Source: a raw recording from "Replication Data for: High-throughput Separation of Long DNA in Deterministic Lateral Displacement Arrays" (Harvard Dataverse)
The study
The authors push purified, dye-stained DNA of different lengths by pressure through PDMS micropillar arrays (deterministic lateral displacement) and record where across the channel it travels. There are no cells or enzymes; motion is passive transport.

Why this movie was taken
It is one of many inlet and outlet recordings made to compare DNA length, concentration and flow speed. Here phage T4 DNA (166 kbp) is at the lower of two concentrations, 2.3 µg/mL, in 5x TE with 3% beta-mercaptoethanol and Pluronic, at 10 mbar (about 66 µm/s mean in the gaps). The sample enters along one side, next to DNA-free buffer. Grey is widefield fluorescence of YOYO-stained DNA; pillars are unstained (pitch about 18 µm, gaps 2.8 µm, row shift 1/50). The view is the array outlet, 10x, 1.6 µm/pixel, field about 819 µm; flow is inferred to run bottom to top. The 220 consecutive raw frames, 101.7 ms apart (exposure 100 ms), cover 48.84 to 71.12 s of a 120 s recording. They are lightly smoothed, with fixed contrast and gamma 0.7. Flow start time is unknown, and brightness cannot be compared between movies.

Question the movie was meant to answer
Where across the array outlet does this DNA travel at this pressure and concentration, and does its lateral distribution change over time?

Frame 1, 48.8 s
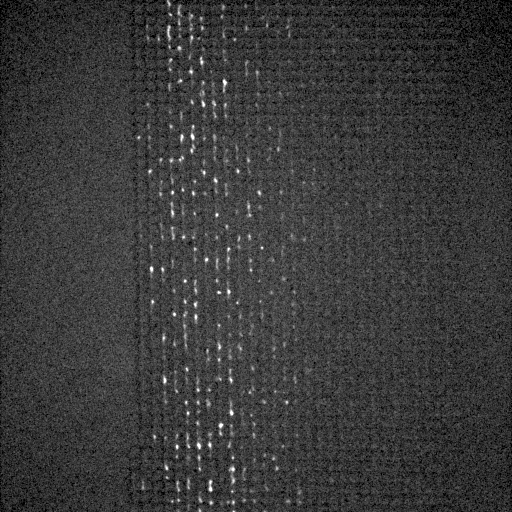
The system is long, flexible DNA carried passively through a tilted pillar lattice. Each T4 molecule has a contour length above 50 µm but rests as a coil a few micrometres across, comparable to the 2.8 µm gaps. In deterministic lateral displacement, objects below a critical size zigzag with the mean flow, while larger ones are bumped along the tilted pillar lines. The usual rigid-sphere estimate gives roughly 0.6 µm for this geometry, so a T4 coil should be displaced, but shear can stretch and thin it and weaken that. The recording asks where the molecules exit, and whether that changes with time.

Right now DNA is already crossing the outlet as sparse, separate objects, concentrated roughly 45–160 µm from the array's left edge, with a fainter tail reaching about 270 µm; the rest of the array is nearly empty. Molecules occupy discrete lanes between pillar columns, and those lanes lean left toward the outlet by about 1 in 50, matching the row shift. This fits displacement, though a single frame cannot show that molecules stay in their lanes. Compact spots sit beside streaks of 20 µm or more, longer than the roughly 7 µm of exposure blur expected, so some DNA is probably extended, or several molecules are following each other. No large-scale waves or clumps are evident.

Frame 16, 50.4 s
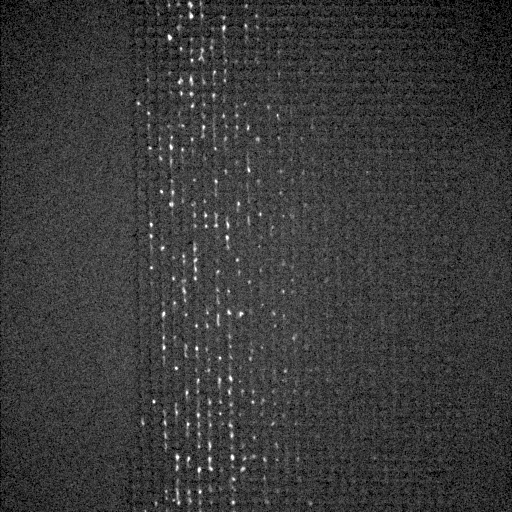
The flow is carrying DNA molecules toward the outlet along their lanes, as displacement requires. Two isolated, compact molecules near the array's left edge can be followed: each advances about 55 µm in 1.6 s, roughly 35 µm/s, crossing about three pillar rows with no visible jump to a neighbouring lane. This confirms the inferred flow direction. Their average is about half the mean gap speed, as expected if molecules rush through the narrow gaps and slow in the wider spaces between rows.

Three rows is a short test: at a 1/50 row shift, a zigzagging object would switch lanes only about once in 50 rows. The lane pattern itself does not settle it, because pillar columns confine displaced and zigzagging DNA alike to such lanes between switches; longer tracks are needed.

Many streaks carry bright nodes about one pitch apart, probably where DNA dwells between rows, though trains of separate molecules could look the same. The lateral distribution is essentially unchanged despite turnover of molecules, suggesting steady transport over this short interval.

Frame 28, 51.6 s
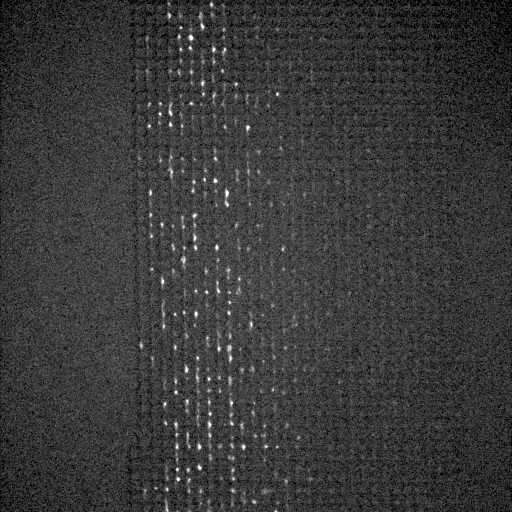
The DNA keeps streaming toward the outlet in its lanes, but individual molecules travel at clearly different speeds. A compact molecule in the lane bordering the array's left edge advances about 120 µm in 1.2 s (roughly 100 µm/s, about seven rows), while one in the next lane covers only about 67 µm (55 µm/s). Neither leaves its lane. Two other molecules farther downstream in the same edge lane make only about 33 and 45 µm/s, so the fast one does not owe its speed to the lane alone. It runs smoothly, without obvious pauses at each row; probably its compact shape, or a position in the fastest part of the flow, lets it pass gaps without being held.

Mid-band, a bright elongated object stays recognizable as it travels some 50–65 µm in one lane, and its length fluctuates between about 40 and 20 µm, ending short. That fits a T4 molecule stretching through gaps and partly recoiling between rows, with its rear catching up, though a closely spaced pair remains possible.

The lateral distribution holds, main band and faint tail alike, so molecules are replaced without the exit position visibly shifting.

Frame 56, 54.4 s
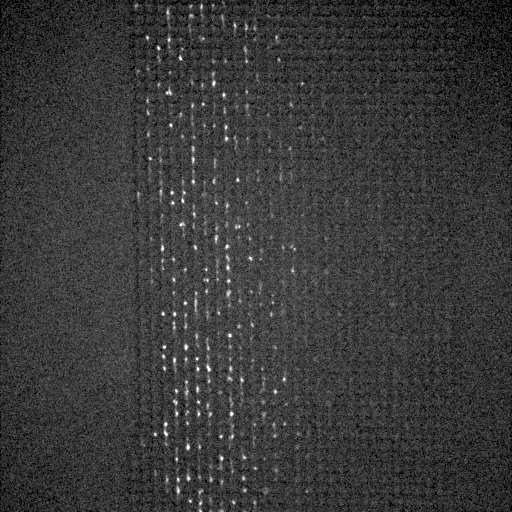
The DNA is still carried in its lanes, and one molecule now gives a longer test of displacement. In the lane along the array's left edge, the fast compact molecule noted at 51.6 s travels another 240 µm or so, about 13 rows in 2.8 s. It shifts about 4–5 µm sideways, as the 1/50 tilt predicts, with no lane switch. Since the start of the excerpt it has crossed about 27 rows, still fewer than the roughly 50 per zigzag step. It averages about 85 µm/s.

A small minority behaves differently. Near the upstream end, at the right margin of the main band, a small, dim object sits in the open space between two rows and creeps sideways at only a few µm/s, reaching the next lane by about 54 s. A fainter one far out in the tail does the same. Both move away from the left edge, against the tilt, as a zigzag step should. They may be shorter DNA, following streamlines that larger coils cannot.

Neighbouring lanes carry unequal loads: a lane in the right half of the main band stays crowded, while the lane to its left is sparse. Exchange this rare would preserve such differences, though uneven supply upstream also contributes. The main band and faint tail keep their positions.

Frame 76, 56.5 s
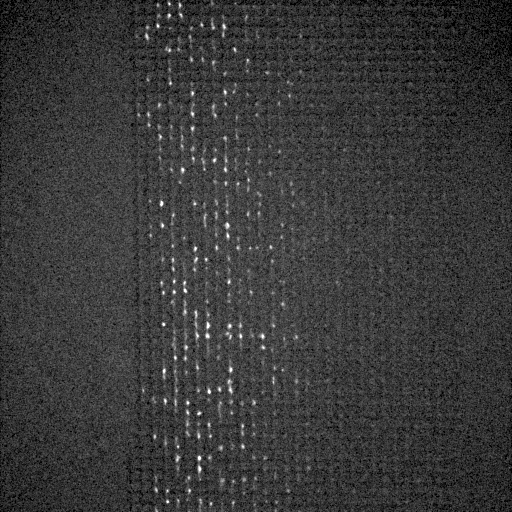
The DNA is still moving steadily through the outlet, and the fast molecule in the lane along the array's left edge now changes pace. It holds about 90 µm/s for the first second, then drops to roughly 35–40 µm/s without leaving its lane, so speed is not a fixed property of a molecule. A change in coil shape, or in its place within the flow, would do this, but the frames cannot separate them.

In the left part of the main band, a bright, slightly elongated molecule advances about 90 µm in 2.1 s (roughly 45 µm/s, five rows) and drifts only slightly left, with the tilt. Coil deformation and repeated dwelling between rows could hold it to this pace.

The crowded right-hand lane stays loaded beside its sparse left neighbour, although its molecules have moved on. That supports limited exchange, but continued uneven supply fits too.

Several molecules now share one pillar row across neighbouring lanes. This is probably chance, since the lattice makes molecules pause at the same heights, and no dense band forms that would suggest a wave. A faint pair in the tail sits less than a lane apart, perhaps DNA draped around a pillar or part-way between lanes. The lateral distribution is unchanged.

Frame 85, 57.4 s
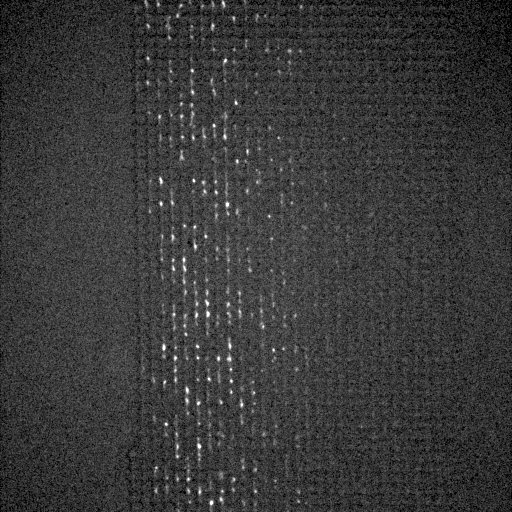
Neighbouring lanes are carrying DNA at similar speeds, and individual molecules advance in steps. In the left part of the main band, two compact molecules in one lane both move two pillar rows in 0.9 s (about 36 µm, 40 µm/s) and keep their two-row separation. They hold position near one row, then hop about 18 µm to the next, which fits slow passage in the open spaces and rapid transit through the narrow gaps. Others advance nearer three rows (50–60 µm/s). The bulk of the stream moves at about 35–40 µm/s, so the earlier fast run in the edge lane was exceptional.

The molecules sharing one row at 56.5 s move downstream roughly together but spread slightly, so their alignment persists briefly through similar speeds; still no dense wave forms.

Near the outlet end, one short streak lies obliquely between two lanes, perhaps DNA draped around a pillar, though no completed lane change is seen. The main band and faint tail keep their lateral positions.

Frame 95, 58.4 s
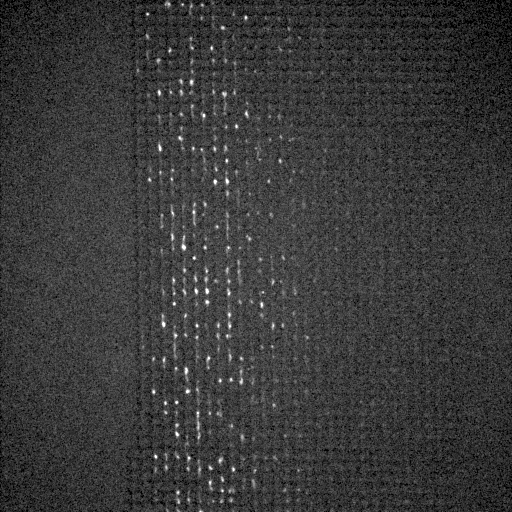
The DNA keeps moving in steps along its lanes, and these molecules show how unequal dwelling can make neighbours travel at different speeds. In the lane nearest the left side of the main band, two molecules two rows apart each advance three rows (about 52 µm/s), keeping their spacing; the leading one alternates between compact and drawn-out shapes, consistent with a coil stretching through gaps and recoiling between rows.

Two lanes to the right, a molecule first appears broad at its rear and narrow at its leading end, perhaps being drawn into a gap. It becomes compact, holds at one row for about 0.4 s, then elongates and hops one row, covering under 30 µm in all. A bulky conformation or brief pillar contact could delay entry to the next gap; the release argues against permanent sticking.

Two small, dim objects near the upstream end, one in the right half of the main band and one in the inner tail, stop advancing and edge out of their lanes into the open space between rows, away from the left edge. That is the direction of a zigzag step, but neither has reached the next lane. Other molecules keep their lanes, and the main band and faint tail hold their positions, so variable stepping changes travel time without visibly shifting the exit.

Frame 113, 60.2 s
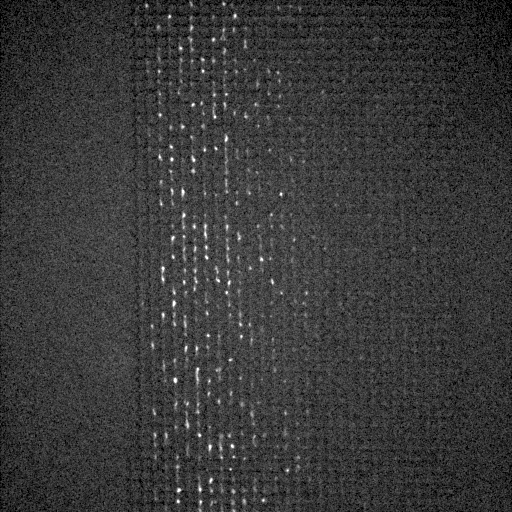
The DNA continues its steady, stepwise transport. Three molecules near the left side of the main band can be followed throughout this 1.8 s interval, each advancing about 70–80 µm, or roughly four rows, at 40–45 µm/s. None changes lane, and their slight leftward drift matches the tilt. Two share a lane and stay three to four rows apart. The leading one changes from compact to drawn out over about one pitch and ends with two nodes, consistent with a coil pulled through a gap while its rear lags between rows, though two close molecules could look similar.

The two small, dim objects that left their lanes before 58.4 s still sit between lanes, creeping sideways at a few µm/s while neighbours stream past. The open space between rows evidently carries little flow, so a lane change takes seconds.

In the crowded right-hand lane, a bright head now precedes a thin, nearly continuous trail about 90 µm long. This exceeds the contour length expected of one T4 molecule, even allowing for dye lengthening and a few micrometres of blur, so it is probably several molecules in file, perhaps overlapping or entangled.

The main band and faint tail stay in place, so exit position remains stable.

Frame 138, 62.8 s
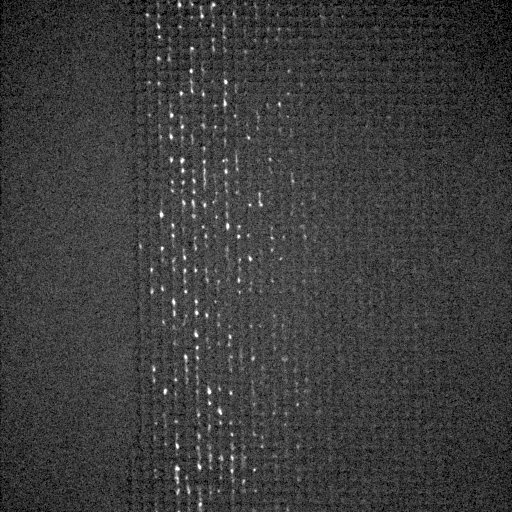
The DNA in the faint tail mostly travels like the main band, but two small objects now complete lane changes. One in the inner tail, about 190 µm from the array's left edge, reaches the next lane at about 62 s after more than 4 s between rows, then resumes moving toward the outlet. Another, in the right half of the main band, does the same by about 62.7 s. Both shift one lane away from the left edge, the zigzag direction, and both are dimmer than typical main-band molecules, so they may be shorter DNA near or below the critical size.

Larger objects keep their lanes. One compact tail molecule advances about 145 µm in 2.6 s (55 µm/s, eight rows) and drifts only about 3 µm left, as the tilt predicts. Another, about two lanes to its left, steps roughly one row at a time, pauses briefly, then draws out, averaging 35–40 µm/s. The tail may therefore mix DNA that entered or was displaced differently with DNA that occasionally zigzags.

In the crowded right-hand lane, the bright head appears to advance only about 35 µm/s while its 90 µm trail gathers into two nodes about 35 µm apart. Connected or entangled DNA retracting toward a slow head would do this, but separate molecules catching up fit too.

The overall lateral distribution remains steady.

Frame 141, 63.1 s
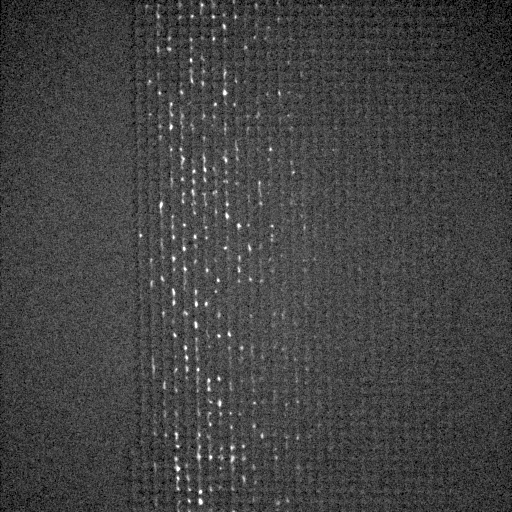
The DNA molecules hop on their own schedules, and this 0.3 s interval resolves single hops. Several advance just one row (about 15–18 µm, 50–60 µm/s averaged over the hop). In the left part of the main band, a bright molecule creeps for 0.1 s, is drawn out along its lane, then gathers at the next row with a short trailing strand. The slow head in the crowded lane does much the same, whereas the lower of the two nodes well downstream hops first and then holds for about 0.2 s; the edge-lane molecule also moves early and then pauses. Lanes therefore do not pulse together, as expected if each coil's conformation and phase set its gap entry.

In the tail, one molecule's front moves about a row ahead while its rear stays, lengthening it from roughly 20 to 35 µm. This is within one T4 contour length and supports stretching, though a close pair remains possible. Lanes and lateral distribution are unchanged.

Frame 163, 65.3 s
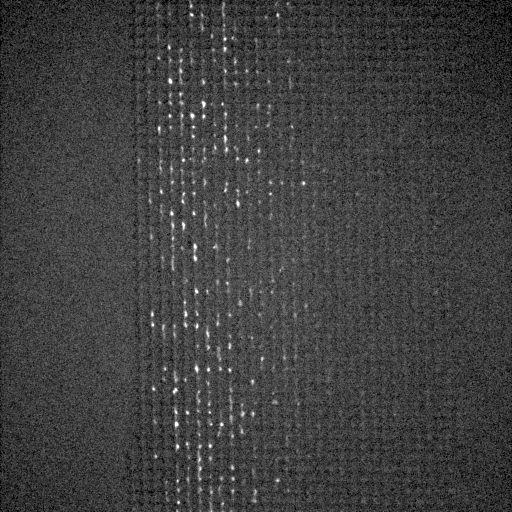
The DNA keeps moving stepwise, and the lane along the array's left edge now carries a molecule at moderate speed. This compact molecule advances about 118 µm in 2.2 s (roughly 54 µm/s, six to seven rows). A bright, intermittently drawn-out molecule two lanes inward covers nearly the same distance, about 120 µm. Both drift only 2–4 µm left, close to the tilt, without switching lanes. The edge-lane molecule has held its lane since entering the view at about 51 s, some 30 rows, and it moved at only about 35–40 µm/s before this faster stretch. Like the earlier fast molecule, it shows that pace changes within one lane, so conformation or position within the flow probably matters more than which lane DNA occupies.

In the left half of the main band, two molecules in adjacent lanes each advance one row in about 0.4 s, while their left neighbour holds its row and moves on afterwards. That again points to independent dwelling before each gap.

The crowded right-hand lane remains loaded, and a compact molecule near the tail's outer limit, about 265 µm from the edge, shows the distribution has not visibly narrowed or shifted. The whole view, including the DNA-free wall, is brighter in this interval, so the haze is stray light rather than more DNA.

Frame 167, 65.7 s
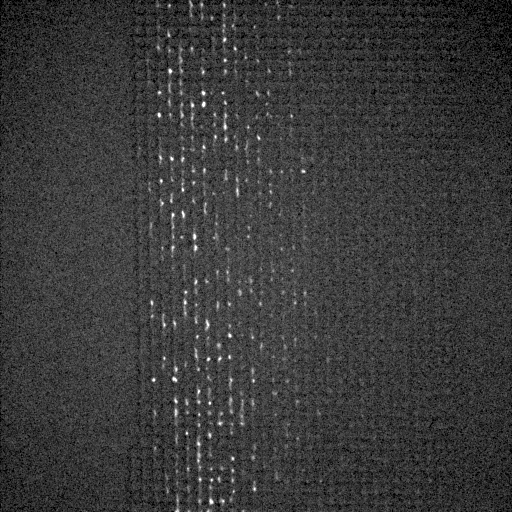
The DNA advances by about one row, and several molecules appear to move as linked two-part bodies. Three bright doublets, two within the main band and one at its right margin, each shift about 18 µm in 0.4 s (45 µm/s) and keep their nodes one pitch apart. Midway, each shows a third, trailing node or strand before regathering. A single T4 molecule spanning a gap, its front accumulating in the next open space before its rear is pulled through, would do this; close pairs remain possible. These steps nearly coincide, but probably by chance: similar step times will align some molecules, and hopping shows almost no correlation from lane to lane.

Other molecules differ. A compact one in the main band holds briefly, then unravels to roughly 35 µm without regathering, within one contour length. The compact molecule at the tail's outer limit also advances one row, dimming as it draws out and then regathering, so stretching is at least partly reversible.

No lane switch is completed, and the lateral distribution is unchanged.

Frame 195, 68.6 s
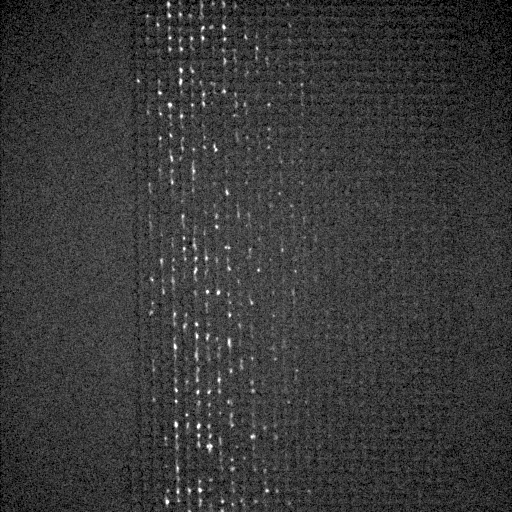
The flow continues to carry DNA in its lanes at about 40 µm/s, and thinly populated stretches of the stream travel with it. A sparse zone spanning several main-band lanes, a little downstream of mid-view, shifts roughly 100–120 µm toward the outlet in 2.9 s, close to the speed of single molecules. This suggests that uneven supply from upstream is carried along as gaps between groups, not that DNA is depleted locally; the zone is ragged, so I would not call it a wave.

One compact molecule near the array's left edge advances about six rows (107 µm, 37 µm/s), roughly one row per half second, with only a small leftward drift and no lane switch. The molecule in the outermost lane, against the array boundary, is the one followed at 65.3 s; it has slowed to about 40 µm/s but still holds its lane, so a few molecules exit farther left than the main band.

In contrast, a dim object at the main band's right margin and a compact one in the tail stop advancing and edge out of their lanes between rows, away from the left edge, as in a zigzag step. Side-by-side spots can thus be molecules part-way between lanes, besides DNA draped around a pillar or chance neighbours. The main band and faint tail remain in place.

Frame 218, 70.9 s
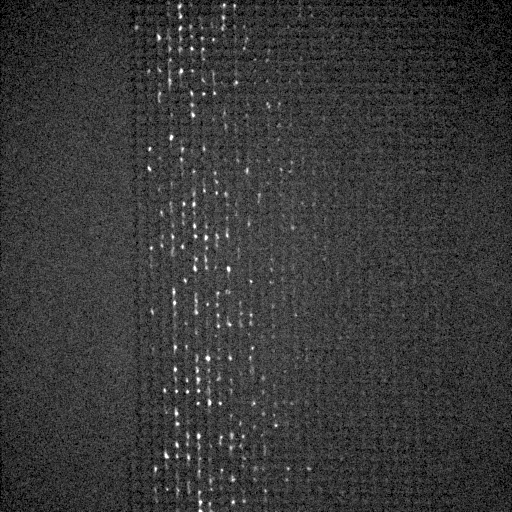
The flow keeps carrying DNA in its lanes at 35–55 µm/s. The molecule in the outermost lane advances about 85 µm in 2.3 s (37 µm/s, roughly five rows), drifting only 2–3 µm left, as the tilt predicts. It has now held this lane since about 51 s, over nearly 44 rows, almost a full zigzag period; it is neither stuck at the array boundary nor returned inward.

One lane change is completed: at the main band's right margin, the dim object that left its lane before 68.6 s reaches the next lane at about 70.3 s, one lane farther from the left edge, and moves on. In the tail, a brighter compact object still creeps the same way between rows without arriving. Such zigzag-like steps remain rare among the many molecules passing.

The sparse zones also move on. One, just downstream of mid-view, shifts somewhat over 100 µm, and another, in the upstream half, about as far. Both match single-molecule speeds, supporting uneven supply carried along rather than local loss of DNA. Four molecules briefly share one row across adjacent lanes, probably by chance, and no travelling front forms.

Near the end of the sampled 22 s, DNA still exits mainly in the same band, with a faint tail to about 280 µm. For most molecules, conformation and dwelling seem to vary travel time far more than exit position, consistent with sustained displacement.

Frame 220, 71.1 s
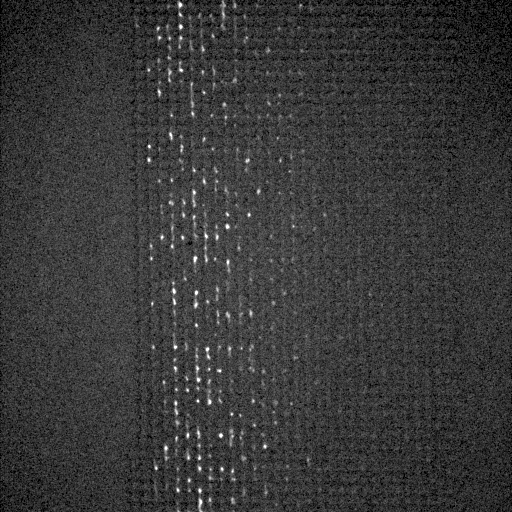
The DNA molecules are caught in opposite phases of the same stretch-and-recoil cycle. In 0.2 s they cover at most about one row. In the middle of the main band, a bright compact molecule sends its front about 15 µm ahead while a thinner strand lags, as expected when flow pulls one part of a coil through a gap first. Farther upstream, a drawn-out molecule does the reverse: its front barely moves while its tail is gathered into a compact spot.

Near the array's left edge, a leading spot holds at one row while the one behind it advances roughly 15 µm, narrowing their separation from about 33 to 20 µm. Dwelling can thus bunch separate molecules, though a single molecule regathering its rear would look similar.

Several lanes again share one row without forming a front. No lane switch is completed in this instant; the compact tail object that left its lane some 3 s ago still hangs between lanes. The lateral distribution is unchanged, so exit position stays stable over these 22 s; earlier and later flow is not sampled.

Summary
Flow carries flexible T4 DNA coils passively through a tilted pillar lattice. The gaps (2.8 µm) exceed the roughly 0.6 µm rigid-sphere critical size, so coils a few micrometres across should follow the pillar tilt, provided shear does not make them effectively too thin. From 48.8 to 71.1 s, DNA moves toward the outlet in discrete lanes leaning left at about the 1/50 row shift. The stream as a whole moves steadily at 35–40 µm/s, single molecules mostly at 35–60. One edge-lane molecule runs at 85–100 µm/s from 51 to 55 s, then slows to about 38 in the same lane. Molecules dwell in the open spaces between rows, then hop about one pitch, with almost no coordination between lanes. Several draw out to 20–35 µm and regather, most clearly at 63.1, 65.7 and 71.1 s, probably as coils are pulled through gaps and recoil. Dense and sparse stretches travel at molecular speed, suggesting uneven supply; no wave faster or slower than the DNA is seen. Most molecules keep their lanes, but a small minority, mostly dim, creeps one lane away from the left edge between rows, taking about 3–5 s (completed near 54, 62, 62.7 and 70.3 s).

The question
The movie answers it for these 22 s. DNA leaves mainly 45–160 µm from the array's left edge, with a fainter tail to about 280–290 µm, very faint objects beyond, and a few molecules in the outermost lanes. The centre of the lane loads stays within about 2 µm, so no lateral shift is seen, although single lanes fluctuate. Two edge-lane molecules cross about 44 rows without switching, close to the 50-row zigzag period. This supports displacement for most DNA, with occasional zigzag-like steps. Without the inlet, total displacement cannot be measured. A companion recording at 1000 mbar and the same concentration shows DNA leaving mainly in the opposite half of the array, so the left-side exit here is not fixed by the array alone.

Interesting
First, coils seem to stretch and recoil at successive rows, which could set travel time more than exit position. I am fairly confident of the stretching, but less sure which streaks are single molecules. Sparse, differently dyed T4 filmed at higher magnification and shorter exposure would separate stretching from close pairs.

Second, a trail about 90 µm long followed a bright head at 60.2 s and gathered into two nodes by 62.8 s. It may be entangled DNA or molecules in file; confidence in entanglement is low. Two-colour mixtures tracked through several rows, across a dilution series, would test whether the parts move as one.

Third, lane changes all go against the tilt, and those seen clearly involve mostly dim objects. Tail objects are also about three times dimmer than main-band ones, more than the uneven illumination explains, although some are bright. Sheared, shorter DNA that sometimes zigzags would explain both; confidence is moderate. Integrated intensity per molecule against lane-change rate, and sizing of DNA collected from the tail by pulsed-field gel, would test this.

